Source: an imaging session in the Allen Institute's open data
# Inhibitory neurons in visual cortex dip when a grating appears, and again when it vanishes

A grating flashed at a mouse might be expected to switch on the inhibitory neurons of its visual cortex. In this mouse, early in learning a visual task, only 8% of them answered promptly and strongly. While the animal sat still, most of the others first became less active. They recovered as the grating ended, fell again, and then rebounded together in front of a blank screen.

The two dips obeyed different rules. The first followed the grating's arrival, and the second was timed by its removal. A new orientation removed the first and spared the second. Walking removed the first dip and the rebound, but left the fall that followed the grating. The inhibitory response to a flash therefore depended on what the cortex had just seen and on what the animal was doing.

## The circuit and the experiment

The upper layers of primary visual cortex contain several families of inhibitory neurons. Other work has shown that parvalbumin cells respond quickly and inhibit the cell bodies of their neighbours, somatostatin cells are recruited more slowly and inhibit dendrites, and VIP cells mostly inhibit other inhibitory cells. Layer 1, at the surface, has its own inhibitory neurons, which lie among axons arriving from distant areas.

Here all these families were targeted together with the calcium indicator jGCaMP8s, in a three-month-old female mouse. Two-photon imaging followed 549 cell bodies for an hour, in eight planes from 40 to 314 µm deep across a patch 400 µm wide. The cells' families are unknown, and excitatory neurons were not visible. Activity is given as ΔF/F, the change in fluorescence as a percentage of baseline. Each cell was sampled about 11 times a second, but the samples fell at varying moments across thousands of flashes, so average timing is much finer than that.

A static grating appeared for 250 ms, followed by a 500 ms blank gap, 4,803 times. About one flash in eleven ran 17 ms short or long. On 134 occasions the grating turned by 90 degrees, and a prompt lick earned water (on eight, the water came free). The mouse was an impulsive beginner, starting a bout of licks about every 3 seconds. For 54 minutes it caught 68 of 90 changes (76%), but it also licked at 31% of comparably timed repeats. Then it quit, and ignored 36 changes in the last six and a half minutes. It seldom walked. These habits supplied many flashes without movement, including some changes.

## 1. A few deep cells mark the start and end of the grating

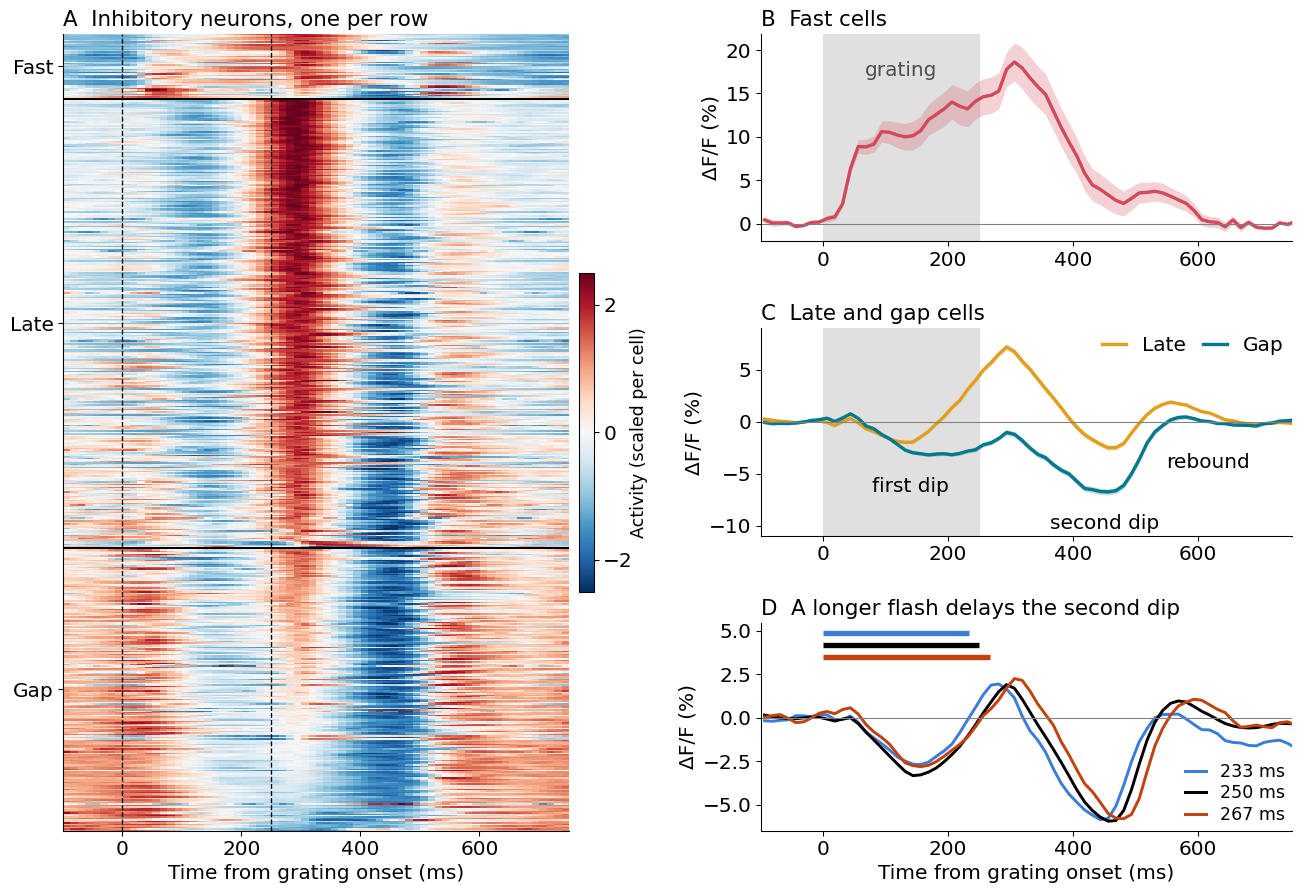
The figure shows average responses to repeated gratings. Panels A–C include flashes with movement, which makes the dips shallower. Nearly every cell (542 of 549) had a time course that reproduced between alternate minutes of the session. Three descriptive groups are useful, although they grade into one another.

Forty-five **fast cells** jumped by more than 3% as soon as the grating appeared. They were halfway up at a median of 39 ms, and their mean response was about 8%. Most (32 of 45) stepped up again when the grating vanished, with almost the same delay of 38 ms. Counting even the smallest reliable rises, about a fifth of all cells responded early.

Fast cells were absent near the surface. None was among the 173 cells at 118 µm or shallower, whereas they made up 14% of cells from 196 µm down and about a fifth at 236 µm. This also argues against stray light from the screen, which would have reached every plane.

Their speed and depth suggest parvalbumin cells driven by layer 4 or the thalamus. That is a guess from their behaviour. Whatever their family, strong prompt responses came from a small minority, although calcium could miss a brief extra spike in the others.

## 2. The majority fall, rise, fall and rebound together

Of the other 504 cells, 321 were **late cells**, which peaked around the end of the grating. Their agreement was close: four-fifths peaked between 282 and 312 ms. The remaining 183 were **gap cells**, most active during the blank or just as the next grating arrived.

Both groups followed one sequence in the still mouse. Their mean activity fell by 3.4% to a first low near 160 ms, recovered to a peak near 300 ms, and fell to 5.7% below the starting level near 470 ms. It then rebounded by 6.2%, peaking near 580 ms, although nothing on the screen had changed for a third of a second. The first dip was reliable in 399 of the 504 cells and the rebound in 435. Allowing for the slow decay of calcium, estimated activity dropped to under half its average in each dip and reached about twice its average in the rebound.

The rebound was widely shared. The strongest tenth of cells supplied only a quarter of it. It appeared on 85% of still flashes, with a continuous spread of sizes, and one rebound did not predict the next (correlation 0.03). Yet it was a small part of any one cell's signal: the average flash response explained about 1% of a typical cell's frame-to-frame variance, noise included.

One explanation for the dips is that the fast cells silence the others. Another is a brief loss of excitation to the whole network. Inhibitory cells in visual cortex depend heavily on local excitation, and can even lose activity when they are stimulated, because they shut down their own source of drive (Sanzeni and colleagues, 2020). The two could work together, and this recording cannot separate them.

## 3. The end of the grating sets the time of the second dip

The two peaks lay 280 ms apart, which corresponds to about 3.6 Hz. Mouse visual cortex is known to produce visually evoked oscillations at 3–5 Hz (Einstein and colleagues, 2017), which have been linked to its loop with the thalamus (Nestvogel and McCormick, 2022). Familiar stimuli promote a similar rhythm (Gao and colleagues, 2021). If the grating's arrival had set off such ringing, the rebound should have come at a fixed time, however long the grating stayed.

It did not (panel D above). About 200 flashes lasted 233 ms and as many lasted 267 ms. Fast cells answered the onset at the same moment whatever the length, but the second dip and rebound moved with the grating's end. With the mouse still or nearly so, the rebound was halfway up at 491 ms on short flashes, 508 ms on standard ones and 525 ms on long ones, each to within about 5 ms. In all three cases that is 258 ms after the grating vanished.

The sequence is therefore best read as two reactions, one to the grating's arrival and one to its removal. Each begins with a step in the fast cells, followed by a dip and a recovery in the majority. The circuit behind the known oscillations may still supply the quarter-second delay, but if so, the grating's removal restarts its clock.

## 4. A new orientation removes the first dip only

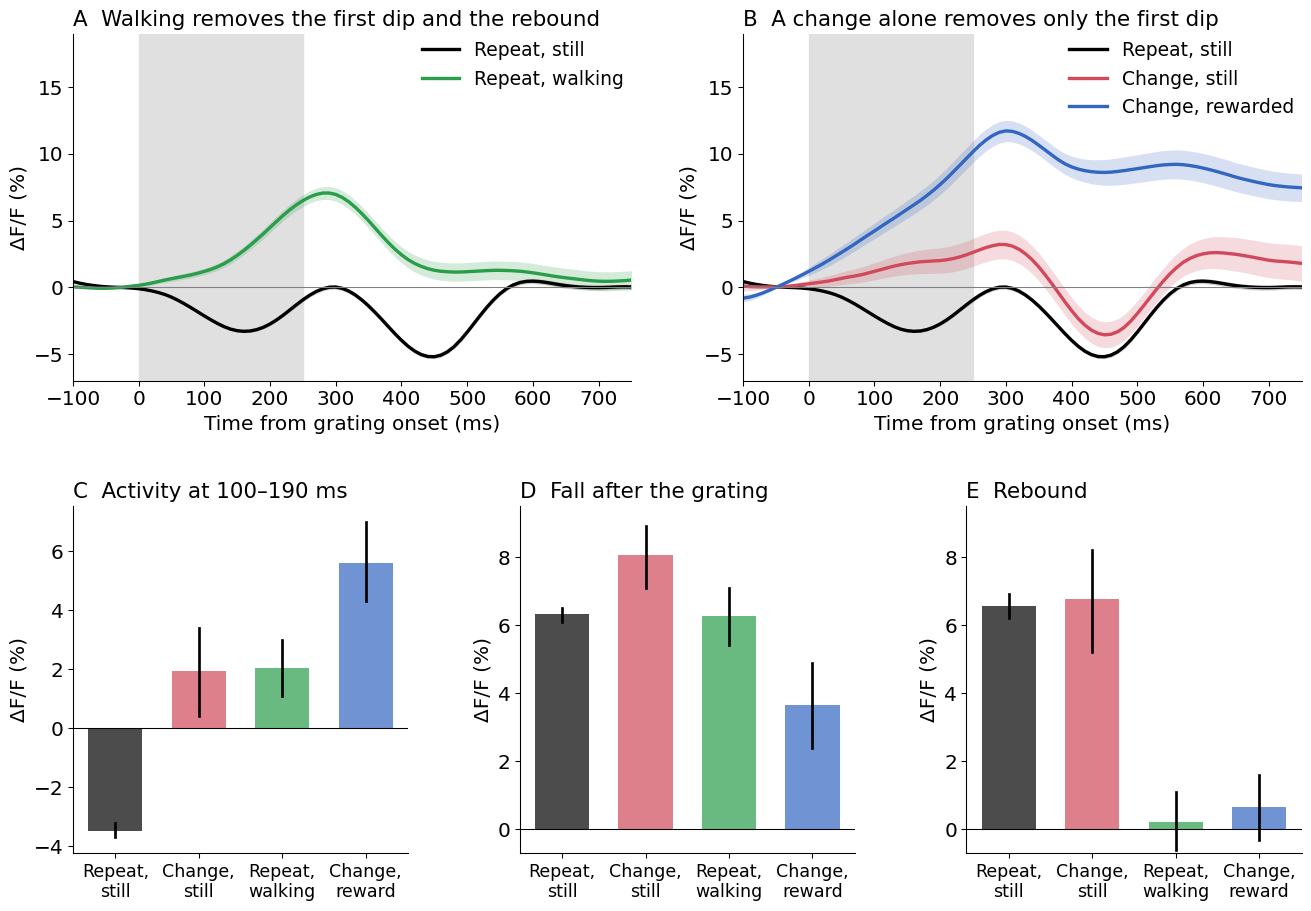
The figure follows the late and gap cells. Its traces are smoothed over about one imaging frame, and the lines on the bars are 95% confidence intervals.

When the grating turned, the first dip became a rise. Between 100 and 190 ms, activity was 4.2% above its starting level, compared with 2.8% below on the flash just before. Across all changes, 245 of the 504 cells were reliably more active in this window than on the preceding flash, and none was reliably less active.

Changes usually bring licks and water, so the telling cases are the 39 that the mouse sat through without moving. On these the dip still vanished. Early activity rose by 1.9% (interval 0.4 to 3.4), mostly in the two deepest planes, against the usual fall of 3.4%. The dip was back in full on the very next flash. Fast cells also responded half as strongly again to the change, 12.2% against 8.1%, so their response alone cannot set the depth of the dip.

The second dip and rebound survived. The rebound measured 6–7% after these changes, as it did after repeats. Of the 39 changes, 32 came after the mouse had quit, but repeats in that period still produced a first dip (2.7%) and a full rebound (6.5%). The cortex went on registering changes that the animal no longer reported.

The probable mechanism is adaptation specific to the stimulus. Repetition would weaken the excitation carried by one set of orientation-tuned neurons, leaving too little to hold the inhibitory population up after the first volley. A new orientation would recruit a rested set, which fills the dip. Nothing here requires the circuit to predict the next stimulus.

## 5. Even slight movement suppresses the rebound

The mouse walked during only 135 repeated flashes, at about 2.4 cm/s. Walking lifted the mean level of late and gap cells from 7% to 30% and abolished the first dip. Early activity rose by about 2%, and the rebound shrank to under 0.5%, indistinguishable from zero. Walking without licking had much the same effect. Fast cells kept their onset response (10.1%), so the visual signal still arrived.

The fall after the grating also remained. It measured 6.3% from the peak, walking or still, but during walking it began higher and only returned the signal to about its starting level. Allowing for the decay of calcium, estimated activity still dropped by about a third, then recovered without overshooting.

The loss of the rebound was graded and began with fidgets. It measured 6.5% with the wheel motionless, 4.0% when it moved at 0.15–0.5 cm/s, and 1.0% at 1–2 cm/s. High activity alone did not explain this. Still flashes that began from an unusually high level (21%) kept a rebound of about 5%, whereas moving flashes that began from a similar level (23%) had almost none.

Movement probably also explains why rewarded changes had a rebound of just 0.8%, since mistaken licks at repeats cut it to 1.4% without any reward. Nor did the size of the mean response separate success from failure while the mouse was working. It peaked at 11.8% on hits and 11.3% on the 22 misses. However, the mouse moved about as much on those misses, and on ten of them it licked within about a second.

Locomotion is known to recruit several inhibitory families (Dipoppa and colleagues, 2018). A plausible mechanism here is that the arousal accompanying movement keeps thalamus and cortex depolarised, so they cannot fall silent and rebound. Gao and colleagues note that familiarity-evoked oscillations are smaller but still strong in moving mice, so the rebound may be a different phenomenon.

## 6. The rebound reaches layer 1 last

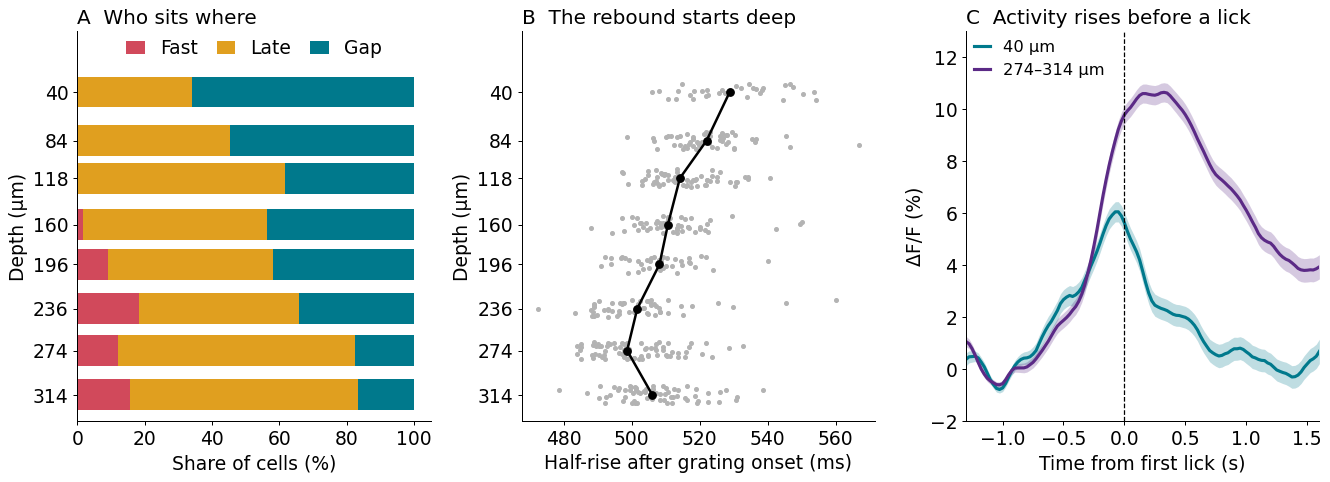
The make-up of the population changed with depth (panel A). Gap cells were about two-thirds of cells at 40 µm and half at 84 µm, but only 15–20% in the two deepest planes. Superficial inhibitory activity was therefore weighted towards the blank, and deep activity towards the grating. VIP cells are known to be suppressed by familiar images in this task and to ramp up between them (Garrett and colleagues, 2020). Some gap cells may be VIP cells, though those at 40 µm more likely belong to the families native to layer 1. On average, gap cells here rose abruptly and then held a plateau, with little sign of a ramp.

The rebound had an order (panel B). It was halfway up at 497 ms at a depth of 274 µm, at 511 ms at 160 µm, and at 527 ms in layer 1. Fast cells were the earliest group, at 492 ms. Cells largely kept their places in the order between alternate minutes (rank correlation 0.82, among 408 cells with a clear rebound). The planes at 84 and 274 µm were scanned simultaneously and still differed by about 25 ms, so the order of scanning did not create the delay. The deepest plane broke the trend, at 507 ms.

Large rebounds at depth went with large rebounds in layer 1 on the same flash (correlation 0.69), although background fluorescence may contribute to that. This looks like one event that appears first in deep layer 2/3 and climbs to the surface. Renewed thalamic input is one guess, but the plane nearest layer 4 was not the earliest. Slower calcium signals in superficial cell types could account for some of the 30 ms.

## 7. Most cells become active before a lick

The mouse's 556 isolated, unrewarded lick bouts revealed a second pattern, on top of the average flash response (panel C above). In the third of a second before the first lick, 462 of the 549 cells became more active and only six became less so.

Layer 1 and the cells at 274–314 µm climbed almost together, most steeply about 200 ms before the lick. The wheel had begun to stir by then, although its movement reached half its peak only 100 ms before the lick. The depths differed mainly in how long they stayed up. Half a second after the lick, layer 1 had lost most of its rise, while the deep cells were still near their peak.

Input from motor areas or arousal systems could produce this rise, and unseen movements of the face could come first. Part of it is probably the filling-in of the dips: two-thirds of these licks came 300–600 ms after a grating appeared, and the peaks kept time with the flashes more closely than with the licks. Activity in the previous flash cycle only weakly predicted a mistaken lick, scoring 0.64 on a scale where 0.5 is chance and 1 is perfect. The animal's recent behaviour and task context scored 0.71, and adding the cells barely improved on that.

## 8. The gap carries a slow trace of orientation

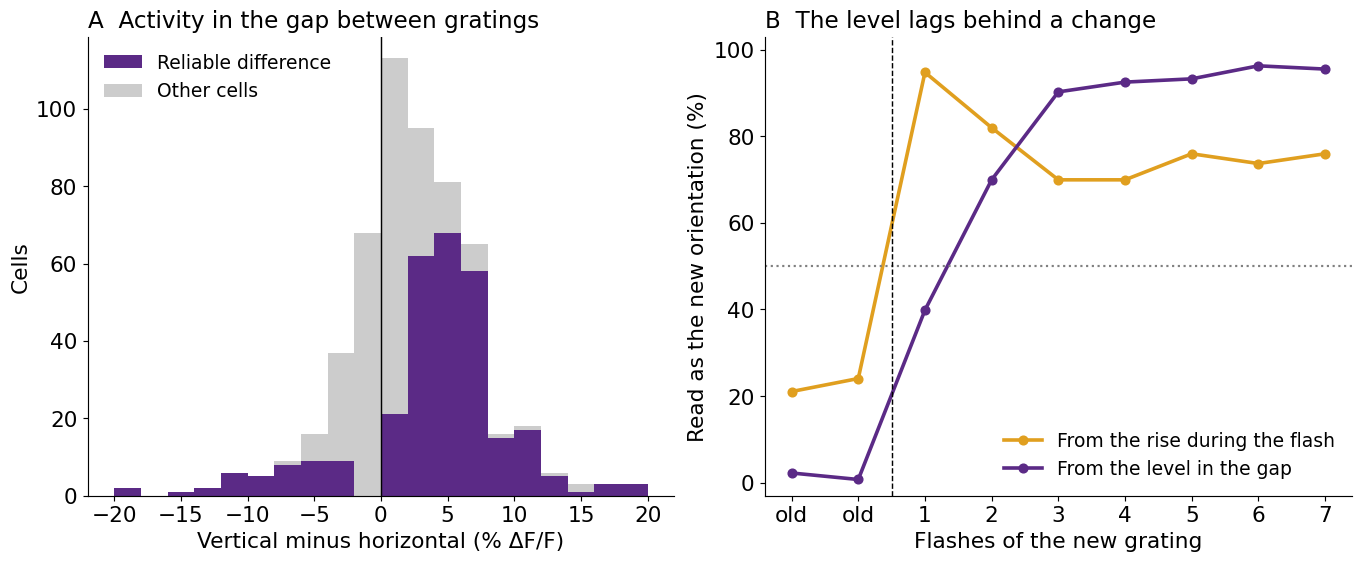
Although they shared one sequence, the cells were selective. Late in the blank, 295 cells (54%) differed reliably according to the orientation being repeated, after allowing for movement. Of these, 253 were more active between nominally vertical gratings than between horizontal ones, and this bias held at every depth. The rebound itself was the same size for both (6.3% and 6.2%), so the information lay in the level on which the sequence rode. That level identified the orientation on 94% of held-out flashes, against 50% with shuffled labels, and did equally well in the still mouse.

The level was slow to update. After the first flash of a new grating, it indicated the new orientation only 40% of the time. This rose to 70% after the second flash and 90% after the third, with a similar lag when the mouse had quit. The rise during the flash, in contrast, indicated the new orientation at once (95%), then settled near 75% on later repeats.

Many cells also distinguished gratings turned by 180 degrees, which should differ only in where the stripes fall. During the flash this held for 71% of fast cells, 45% of late cells and 16% of gap cells, although the contrast narrowed when only the rise was considered. Fast cells may draw on inputs tied to particular positions, while gap cells pool more widely.

A trace lasting two or three flashes could serve as the reference against which a change stands out. The simpler possibility is that calcium accumulates in these cell bodies and clears slowly. This recording cannot tell lingering firing from lingering calcium.

## How far this goes

These results come from one patch of cortex in one mouse on one day, so they cannot show whether training created the sequence. The pupil and face were not measured here, and a still wheel does not guarantee a still animal. Requiring stillness only before the flash gives a first dip and rebound about a fifth smaller.

The surrounding mesh of inhibitory fibres carried the same sequence as the cell bodies, and was nearly as bright. With that background fully subtracted, 91% of late and gap cells still showed a first dip and 81% a rebound, including 31 of the 32 that stood out most from their surroundings. About a quarter of late cells then counted as gap cells. Subtracting a further fifth of the background erased the rebound in about half of the cells but left the first dip in 80%. The population pattern is therefore firmer than the exact count of cells taking part.

The most direct next test would record excitatory neurons and the thalamus during much longer flashes. That would pull the two reactions apart and show whether excitation fails before each dip.

